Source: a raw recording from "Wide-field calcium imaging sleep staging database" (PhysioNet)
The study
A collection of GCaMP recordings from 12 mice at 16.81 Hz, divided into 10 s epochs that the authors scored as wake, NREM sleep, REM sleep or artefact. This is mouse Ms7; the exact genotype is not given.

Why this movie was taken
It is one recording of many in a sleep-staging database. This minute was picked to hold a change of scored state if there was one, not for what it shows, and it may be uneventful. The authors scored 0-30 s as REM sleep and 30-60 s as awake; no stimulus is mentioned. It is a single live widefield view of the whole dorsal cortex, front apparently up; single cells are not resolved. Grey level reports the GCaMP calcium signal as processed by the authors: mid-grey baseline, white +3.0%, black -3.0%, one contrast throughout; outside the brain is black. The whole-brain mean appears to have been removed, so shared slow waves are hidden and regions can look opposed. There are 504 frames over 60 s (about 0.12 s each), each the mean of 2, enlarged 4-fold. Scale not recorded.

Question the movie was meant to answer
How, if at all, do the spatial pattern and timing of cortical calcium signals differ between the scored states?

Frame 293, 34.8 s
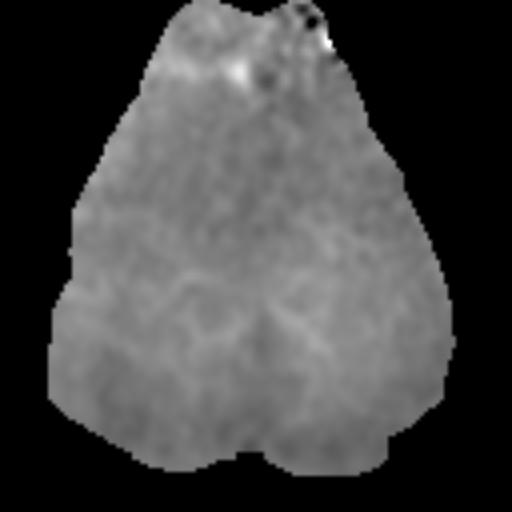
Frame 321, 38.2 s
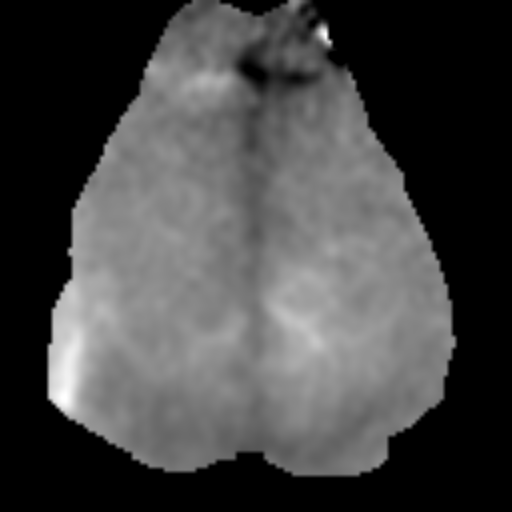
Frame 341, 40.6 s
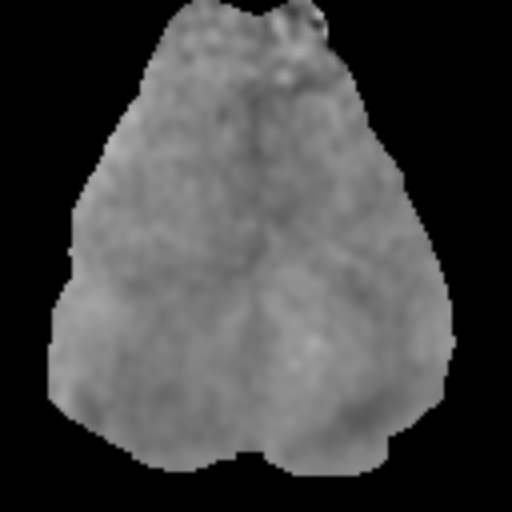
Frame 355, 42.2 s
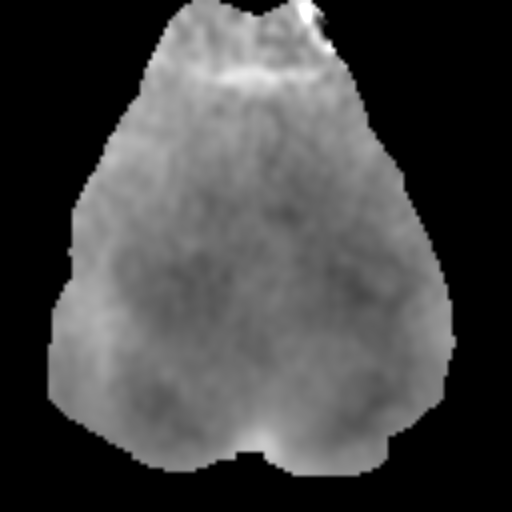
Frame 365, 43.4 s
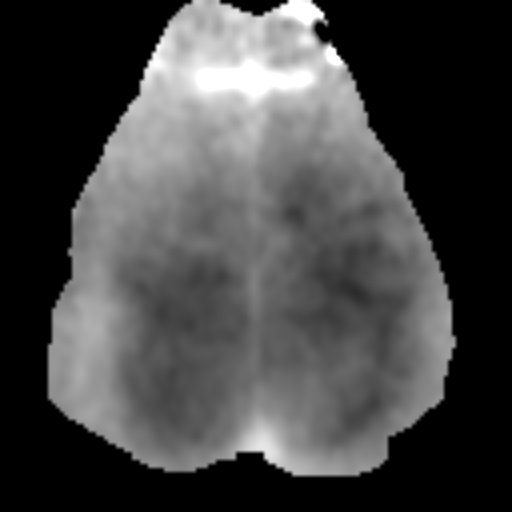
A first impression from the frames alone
After the scored REM-wake boundary, the system changes in two steps: the venous signal reverses first and the cortical map inverts about 5 s later. Seen: nothing switches at 30 s. The REM-like parietal-high map continues. The sinus and right frontal branch turn dark from about 35.5 s, while parietal cortex is still bright at 35.9 s. Parietal cortex inverts only from about 41 s and is clearly low by 43.4 s. Known: cerebral blood volume falls from REM to waking in other mouse work [PMC7758068], and acetylcholine is high in both states. Inference: the venous reversal may mark the real arousal or first movement, with the cortical change following through haemodynamics or neuromodulation. The notes treat the lag as one delay and do not separate the two steps. The 10 s scoring could also misplace the boundary.

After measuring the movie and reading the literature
Waking from REM: vein-first order not repeatable
In one recording of a mouse leaving REM sleep, the front brain veins darken about 5 seconds after the scored boundary and the cortical pattern starts to shift at about the same time, turning over steeply 5 seconds later, but the same order of dark veins then cortex appears in only one of three such recordings.

Dark veins followed by an inverted cortical map occur in 1 of 3 REM-to-wake recordings examined. Cause could not be tested: no EMG, pupil, movement, reflectance or unsubtracted data are supplied.

What is seen here is real. Nothing changes at the 30 s score boundary. The front venous junction and its right branch darken at 35.5-35.6 s, and parietal cortex falls steeply from about 40.3 s, a time stable across fits. So the main cortical phase does come about 5 s after the venous drop.

Three results limit the two-step reading. First, the veins do not change state: they return to zero at 41.0 s and overshoot to +2.5%, they had dipped in REM, and the posterior sinus has no onset. Second, cortex does not clearly wait. Raw parietal signal first bends at 36.3 s (95% about 35-37.7 s), and the map with interior mean removed bends at 33.4-35.1 s, as early as or before the veins. Against this, the early slope lies within the REM range, and stricter thresholds give 39-40 s, so the lag depends on the definition of onset. Third, veins and parietal cortex already see-saw in REM (r = -0.89, no lag), and 5 of 5 venous troughs are followed by a parietal trough 2-7 s later. At 46-84% of arbitrary times a venous excursion precedes by 2-8 s.

Something else does happen near 36 s: the REM relation of veins and parietal cortex breaks and does not return, a left-edge signal begins that bursts four times, and 9 of 10 frame-change outliers come after it, although the one in REM is larger than that at 36.8 s. I infer one arousal with movement, later than the epoch edge, followed by a gradual map change.

Other recordings. In Ms11 the sinus changes before the map (34.0 and 42.4 s) but brightens. In the second Ms7 recording the map leads slightly, 18.5 against 19.2 s, although a probable movement event with a dark sinus at 21 s precedes its lasting inversion. Ignoring sign, sinus leads in 2 of 3.

The zero-sum processing can shift raw parietal values, but the steep phase survives its removal within the interior.

Nearest known work is PMC7758068: blood volume reverses within seconds on waking from REM. PMC9653484 gives opposite REM/wake levels for motor and visual-retrosplenial cortex. Left over is only the order, seen once with this sign. Many transitions aligned to EMG would decide it.

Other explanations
1. True two-step sequence, veins first and cortex about 5 s later (about 10%). For: two robust break times in this movie (35.5 and about 40.3 s); sinus precedes map, ignoring sign, in 2 of 3 movies (35.8 then 40.0 s; Ms11 34.0 then 42.4 s). Against: sign opposite in Ms11; map first in Ms7_fc8; mean-free map bends as early as the veins; high null rate. 

2. Movement or optical artefact alone (about 12%). For: left-edge bursts and frame-change outliers. Against: no fine-scale interior outlier above 5 robust SD; smooth bilateral map that lasts to the end. 

3. Purely haemodynamic map inversion (about 10%). For: vessel-shaped features invert with cortex; blood volume reverses within seconds at REM-to-wake in published work. Against or unresolved: no separate reflectance channel; some resemblance to published calcium REM/wake contrasts. Sign caution: vessel dilation goes with lower uncorrected fluorescence, so dark veins do not simply mean less blood. 

4. Slow drift (about 3%, contributory). Lateral-frontal cortex climbs from -0.6 to +0.4% over the minute; this may pull the early map bend forward, but not the steep phase.

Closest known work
Nearest: PMC7758068 (opened, passages). Same: REM-to-awake is the largest blood-volume transition, reversing within seconds, with arteriole constriction. Differs: windows over vibrissa cortex and single arterioles; in the passages read no sinus timing and no calcium map. 

PMC9653484 (opened, passages). Same: cortex-wide calcium with global signal regressed out; motor cortex suppressed in REM and more active in wake, visual and retrosplenial the opposite; facial movements raise somatosensory and motor activity. Differs: focus on NREM-to-REM; no vein timing at REM-to-wake in passages read; the low wake area here is parietal-medial. 

PMC12119086 (opened, passages). Same: vessel dilation inversely related to fluorescence, and the sagittal sinus suspected to contribute. Differs: GFP in awake mice, no sleep. 

PMC12459234 (abstract only): spatial gradients at human awakenings in EEG. 

Left as new: only the order of anterior venous signal and map inversion at REM-to-wake, seen in 1 of 3 movies; not found in print in the searches made.

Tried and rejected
Fixed 5 s lag by cross-correlation: peak at 0 s in REM (-0.89) and -0.24 s in wake (-0.79). Junction against map over the minute: strongest at -0.5 s (0.38) here, -0.2 s (-0.40) in Ms11, -8.1 s (0.40) in Ms7_fc8; at +5 s the values are -0.17, 0.02 and 0.09. 

Could processing produce it? Partly. The whole-brain sum is about zero in every interval tested, so a dark front and bright left edge at 36-40 s can alter raw parietal values. Removing the interior mean moves the first bend earlier, to 33.4-35.1 s for the map and 34.1-35.6 s for parietal, but leaves the steep phase at 40.1-40.5 s. Averaging two frames (0.12 s) is too short to matter. The map template used this movie's own REM and late-wake means, and the first bend varies with fit window. The one-minute excerpt allows only one transition. 

Ms7_fc8: junction already dark in REM (-0.4 to -1.6%) and rises after the 10 s boundary. A short event near 21 s (posterior sinus -2.4%, parietal bright, frame change to 34 grey levels) precedes lasting inversion near 28 s, and looks like movement. This counts partly for a vein signal before inversion, but parietal changes at the same moment. 

Ms11_fc10: sinus brightens to +1.2% at 34 s; map first strengthens at 35-37 s, then crosses zero at about 43 s; junction negative only from 50 s; large frame changes at 34-39 s. Map inversion trails the scored boundary there too, by about 13 s. Its template came from its own data.

